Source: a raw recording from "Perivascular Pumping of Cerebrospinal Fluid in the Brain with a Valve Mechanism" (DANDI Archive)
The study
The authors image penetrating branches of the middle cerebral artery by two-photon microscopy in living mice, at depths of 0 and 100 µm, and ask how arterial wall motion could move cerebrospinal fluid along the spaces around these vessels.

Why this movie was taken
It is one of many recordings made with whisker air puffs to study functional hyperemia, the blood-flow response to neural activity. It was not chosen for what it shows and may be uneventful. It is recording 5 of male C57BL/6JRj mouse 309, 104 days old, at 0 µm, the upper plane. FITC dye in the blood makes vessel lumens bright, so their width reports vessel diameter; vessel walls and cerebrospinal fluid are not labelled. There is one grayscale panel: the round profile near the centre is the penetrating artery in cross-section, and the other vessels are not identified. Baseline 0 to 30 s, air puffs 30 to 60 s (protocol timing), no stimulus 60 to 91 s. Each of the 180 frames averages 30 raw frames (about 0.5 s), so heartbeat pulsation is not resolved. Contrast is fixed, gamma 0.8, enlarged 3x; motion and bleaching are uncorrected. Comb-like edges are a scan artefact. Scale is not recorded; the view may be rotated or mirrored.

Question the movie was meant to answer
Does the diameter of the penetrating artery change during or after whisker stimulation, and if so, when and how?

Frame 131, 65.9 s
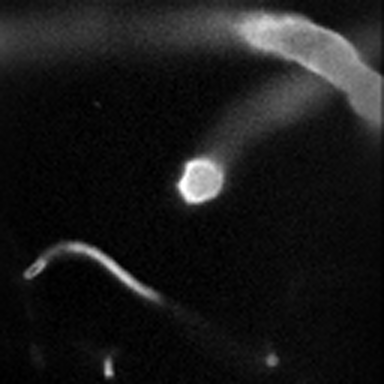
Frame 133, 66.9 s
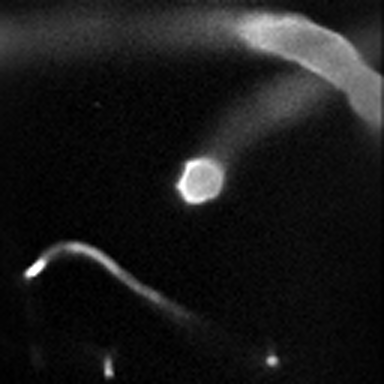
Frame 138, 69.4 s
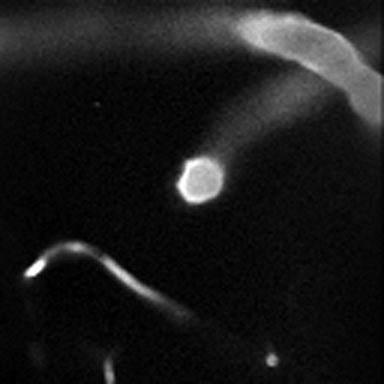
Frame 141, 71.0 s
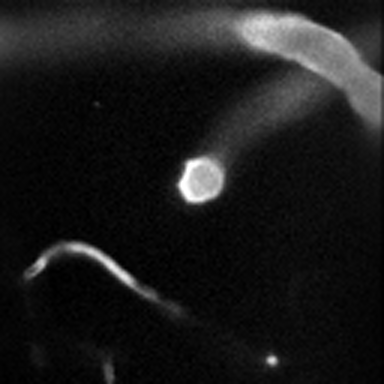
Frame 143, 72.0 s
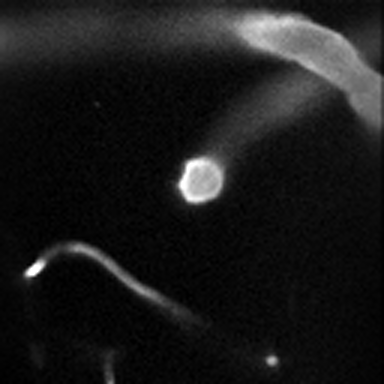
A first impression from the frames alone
A capillary-like vessel switches abruptly to slow, visible packets of cells and plasma as the artery dilates again. Seen: for about 65 s the vessel is filled evenly in every sampled frame. At 65.9 s its bright end gains a dark core and its far end darkens. Dark gaps then recur along it until the filling looks smooth again from about 86 s. Known: red cells exclude FITC, and fast cells blur into an even tone in half-second averages. Inference: flow probably slowed sharply for about 20 s. The direction is unexpected, because the penetrating artery was dilating from about 65 s, which alone should tend to raise downstream flow. The slowing also outlasts that dilation, which is over by about 76 s. A white cell or transient plug, redistribution of flow at a branch, or a fall in driving pressure could each do this. It need not be fed by this artery.

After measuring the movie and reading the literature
Blood in one brain capillary suddenly slows severalfold
In one small vessel, in one of the two recordings of this field, blood abruptly went from taking about half a second to about four seconds to cross the view, shortly after the whisker puffs ended; why it slowed is not known.

The cause is untested: raw frames, a depth stack and cell or wall labels were not available. What can be shown is one switch from fast to slow flow, in one capillary, in one of two recordings of this field.

Red cells exclude FITC (established knowledge), so fast cells blur into grey in half-second averages and slow ones appear as dark packets. Patchiness along the vessel stays low for 130 frames, then steps up at 65.4-65.9 s, with oblique bands. Gaps rise from 0.03 to 1.0-1.5 a frame. The artery and pial vessel do not change with it and focus holds.

Transit was measured from a dot at the upstream end to the vessel's bright end: one frame before (0.5 s), eight after (4.1 s). That is a several-fold slowing, perhaps eight-fold. In separate windows, 3 of 3 before gave one frame and 3 of 4 after gave eight or nine. The first window after the switch gave zero to the bright end, although intermediate points still showed ordered delays of 4, 6 and 8 frames. Short windows are noisier: 4 of 9 before gave one frame, 4 of 5 after gave eight.

Could averaging have made this? A simulation with the same averaging says not alone: at 540 px/s or faster no gaps appear for any train length tried, whereas 66 px/s gives the eight-frame delay. The simulation is less patchy than the vessel, and the vessel brightened before and after the switch, so cell content changed as well.

Two details of the first reading fail. The slowing had not ended at 86 s. Its surprise about the dilating artery has little weight: 1 of 3 dilations here accompanies slowing, and none in the sister recording.

Neighbours also change state. A bottom-edge capillary is quiet from 52.5 to about 66-69 s, and a nearly dark capillary fills at 60.3 s. I infer an ordinary low-flow episode from a plug, constriction or redistribution at a branch (0.65). Diversion into the newly filled capillary is possible but weakly supported.

No other movie of 5 shows a measured slowing; 2 of 5 have brightness changes that resemble intermittent flow. Capillary stalls are well known, and reduced flux without a full stop has been described. The source paper could not be opened. What remains is a clear single example with its onset and transit times, and no claim about capillaries in general.

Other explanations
1. Averaging artefact, same speed with longer cell trains: about 0.03 as sole cause. Simulated fast flow gave 0.00 gaps a frame at 540 px/s or faster for all 4 train lengths; measured 1.0-1.5. Longer or sparser trains may accompany the slowing.
2. Focus or lateral shift: about 0.02. Shifts are smooth; edge sharpness is near unchanged (artery +4%, pial +2%) and change elsewhere at frame 131 is about 1.2 SD above usual. Neither changes transit.
3. White cell or other plug (a form of the best explanation): about 0.25. Fits sudden onset; nothing identifies it.
4. Flow diverted by the curved capillary that filled at 60.3 s: about 0.12. Weak opposite relation to the dot (r -0.40 to -0.50; null 95% 0.33-0.41; three segments tried), no consistent direction in time, no junction visible, 5 s gap.
5. General pressure change or stimulus effect: about 0.15. Of three arterial dilations here (from about 2, 33, 61 s) 1 of 3 accompanies slowing; a larger one in rec_16006568 brought none. Neighbours change in opposite directions.
6. Local constriction (a form of the best explanation): about 0.1; walls unlabelled.

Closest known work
Nearest opened: PMC12340613 (passages). Capillary stalls in mouse cortex lower oxygen; one example (its Fig. 7) has periods of reduced flux without a detected stop. Same: partial, temporary loss of flow in a capillary. Differs: point measurements of flux and oxygen. Left here: onset within one half-second frame, with direction and transit before and after in one image series.
PMC10495839 (passages): most capillary stalls last under 8 s. Same: spontaneous interruptions in single capillaries. Differs: full stops only; small cell shifts still count as flow.
PMC6750893 (passages): flow at capillary branches fluctuates with red-cell distribution. Supports a branch mechanism in general; no sustained abrupt slowing in the passages read.
PMC5841298 (abstract only): capillary flow becomes more homogeneous on stimulation, a population average.
PMC6501506 (Erdener 2019; not in the open collection): probably close; not read.

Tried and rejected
First circular-shift test (p 0.16 before, 0.155 after) let the shifted series re-align within the lag range; redone excluding such shifts. Single-pair frame shifts are ambiguous, with some reverse matches. Within the curved segment the pre-switch delay is zero at this sampling, giving only a lower limit on speed. The automatic quiet-run search missed the bottom-edge stall of the main movie (longest run 3 frames), because its brightness decays; the lower frame-to-frame change (0.008 vs 0.045 before) was used instead. Arc-to-dot timing was too weak to give direction. No micrometre speed: scale unrecorded.

